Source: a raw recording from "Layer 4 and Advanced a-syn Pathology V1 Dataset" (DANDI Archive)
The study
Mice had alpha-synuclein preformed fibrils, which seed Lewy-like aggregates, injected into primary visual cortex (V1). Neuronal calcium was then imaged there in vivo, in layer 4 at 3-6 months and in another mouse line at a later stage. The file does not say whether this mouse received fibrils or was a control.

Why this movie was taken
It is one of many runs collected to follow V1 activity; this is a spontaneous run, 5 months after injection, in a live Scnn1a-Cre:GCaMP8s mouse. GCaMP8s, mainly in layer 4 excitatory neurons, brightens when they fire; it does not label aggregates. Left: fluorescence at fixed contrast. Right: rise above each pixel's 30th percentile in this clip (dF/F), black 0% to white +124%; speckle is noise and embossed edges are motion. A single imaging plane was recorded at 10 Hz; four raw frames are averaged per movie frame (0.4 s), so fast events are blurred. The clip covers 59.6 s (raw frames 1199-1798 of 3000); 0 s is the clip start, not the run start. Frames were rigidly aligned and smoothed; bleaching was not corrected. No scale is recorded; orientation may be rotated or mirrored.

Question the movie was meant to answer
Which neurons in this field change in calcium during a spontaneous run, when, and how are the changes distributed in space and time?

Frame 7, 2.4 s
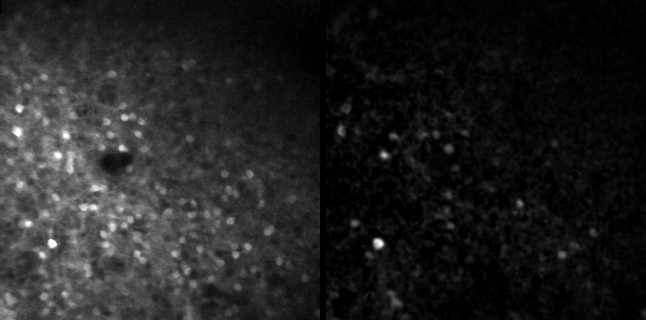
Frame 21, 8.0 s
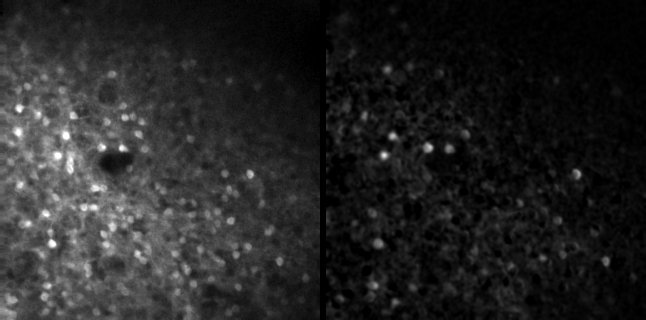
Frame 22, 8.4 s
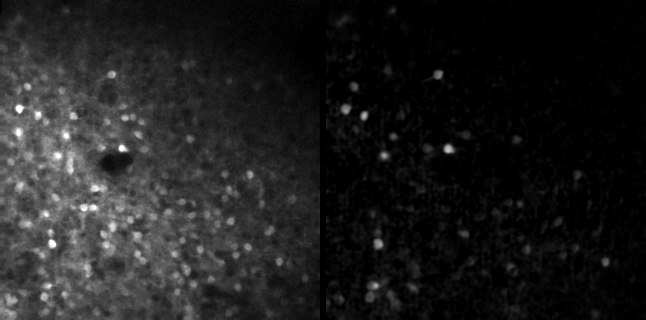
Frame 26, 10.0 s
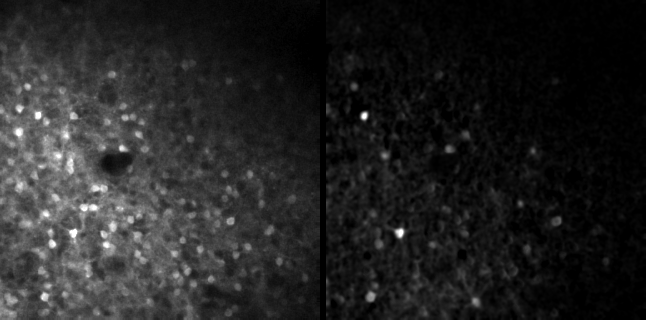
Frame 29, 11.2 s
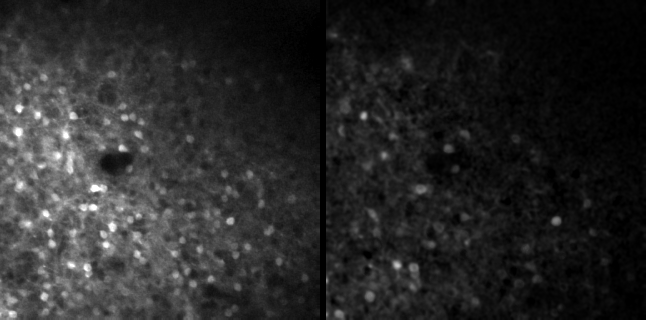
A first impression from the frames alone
A compact local trio is active together again and again across the clip. The notes treat the early pair (1.6-2.4 s), the 'lower cluster' (40.8-42.4 s) and the late field-edge group (54.4-59.6 s) as separate events. Their positions on the contact sheets match: the early responder and its close neighbour are both lit at 1.6 s, both are lit with a third cell at 40.8 and 42.4 s, and all three are raised around 55.2 s. The neighbour fades before the main responder both early and late. In the late episode the third cell leads (ceiling at 53.2 s, still strong at 54.4 s) and the main responder follows at 55.2 s. Recurrent excitation or shared thalamic input to a small local group could produce this (inference). It qualifies the notes' emphasis on mismatched neighbours.

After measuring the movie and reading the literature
Three neighbouring neurons: shared activity not shown
Three neighbouring nerve cells in a mouse's visual cortex were active together in 11 of 150 movie frames, which one minute of data cannot tell apart from chance overlap of three busy cells.

Three labelled layer 4 neurons lie close together below a dark gap in this field of mouse visual cortex. The first reader proposed that separate events were one small group active together repeatedly. The identities are right: fixed marks stay on the same three cell bodies, the field barely moves, and light from the brightest cell does not explain its neighbour.

Most of the timing is right too. The main cell and its neighbour rise within half a second of each other near 1 s. The neighbour and third cell brighten around 40 s, the main cell later and more weakly. Near the end the third cell leads at 53 s, the neighbour follows at 54 s and the main cell at 55 s.

The summary goes too far. The third cell is silent for the first 17 s, so the opening event is a pair. All three are active in 11 of 150 frames, none in the first half; in 88 frames only one or two are.

Is the overlap more than three busy cells would show? The decisive test, the full 300 s at 10 Hz, could not be run. In this minute, shifting the traces against each other gives 5.83 joint frames, so 11 has p=0.139; removing slow trends leaves p=0.16-0.23. Distant triplets with similar activity do as well 23.5% of the time, and among similarly active compact triplets this one ranks 3rd of 13.

Several results lean the other way. The excess is positive throughout, the second half alone gives p=0.086, the neighbour and third cell correlate at r=0.34, p=0.046, and the main cell and neighbour share two onsets, p=0.051. None is corrected for choosing this trio after looking. The test is also weak: it found four added shared transients of moderate size in only 33-64% of trials. The right conclusion is that a group is not shown, rather than shown to be absent.

Near neighbours do correlate slightly more than distant cells, in this movie and significantly in three of five others, though partly dependent on neuropil subtraction. Weak local similarity is already described, as are V1 ensembles tested against shuffles. The same-mouse movies show another field. No source paper was found, and whether this mouse received fibrils is unknown.

Inference: ordinary overlap of active neighbours is the best reading. Recurrent excitation or shared thalamic input is untested, and averaging over 0.4 s could not separate them.

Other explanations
1. Weak co-variation common to neighbours across the field (common input, residual neuropil or local coupling): about 20% as the main cause. For: mean pair correlation falls from 0.098 (8-20 px) to 0.013 (>160 px), near-far p=0.002, and compact triplets together overlap 1.43 times expectation in the main movie. Against: small, and depends on neuropil weight (0.204 at weight 0, 0.076 at 1.0).
2. A dedicated assembly, by recurrent excitation or private shared thalamic input: about 8%. For: the nominal BC and AB results above. Against: no triple onset, changing order, C absent from the first event. Mechanism untested: 0.4 s frames cannot separate direct connection from shared input.
3. Depth shift, motion or light spill: about 2%. Against: the three cells rise at different times, small residual shifts, flat control spots. Not fully excluded for C (sharpness r=0.34).

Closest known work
Nearest: PMC8376248 (passages read): coactive groups in spontaneous mouse V1 activity, tested with circular-shift surrogates. Same: question and null. Differs: layer 2/3, many cells, longer and repeated recordings; its ensembles beat shuffles, this trio does not. Nothing is left as new here except one layer 4 example that fails the test.
PMC4974656 (passages read): tuning similarity in mouse V1 falls with distance, length constant 38 um. Same: weak local similarity. Differs: visual tuning, not spontaneous coactivity.
PMC8489558 (passages read): functional connection probability in spontaneous activity falls with distance in rat whisker cortex. Differs: anaesthetised, electrodes, vertical distance.
PMC10774145 (passages read): stimulating V1 ensembles activates cells within 30 um. Relevant to mechanism; optogenetic, not spontaneous.
PMC8643497 (passages read): fibril-seeded mice show higher synchrony in S1 during whisking, not when stationary. Differs: area, layer, seeding site; treatment of mouse 1095 unknown.
PMC6737089 (passages read): irregular, correlated ongoing activity in layer 4 of auditory cortex. Differs: area, no compact trio.

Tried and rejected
- Neuropil weights 0, 0.7, 1.0 and thresholds 0.15-0.30: joint-frame p 0.086-0.24. Joint-run p fell to 0.088 in one setting and mean r to p=0.053 at weight 0.
- Comparison with all compact triplets made the trio look rare (1.2%); matching for duty cycle removes most of this.
- A check: detection dropped cell B, so its printed trio row is wrong and unused. Its duty-matched far figure (58.5%) included dim cells and is replaced by a check (23.5%).
- A check's power check (100/100) used strong common events on a clean background and was too optimistic; a check replaces it.
- The onset detector misses slow rises (A at 19.2 and about 41 s), so zero triple onsets is weak evidence.
- 'Strongest early responder' is not confirmed: three cells elsewhere score higher in 0-5.6 s (1.26, 0.85, 0.82 against A's 0.70), but A is clipped.
- Excerpting and averaging: picking one minute of 300 s could create or hide the excess; 0.4 s averaging can make separate onsets look joint. A single plane cannot create a vertical overlap of separate somata by projection, but cells above or below may contribute.

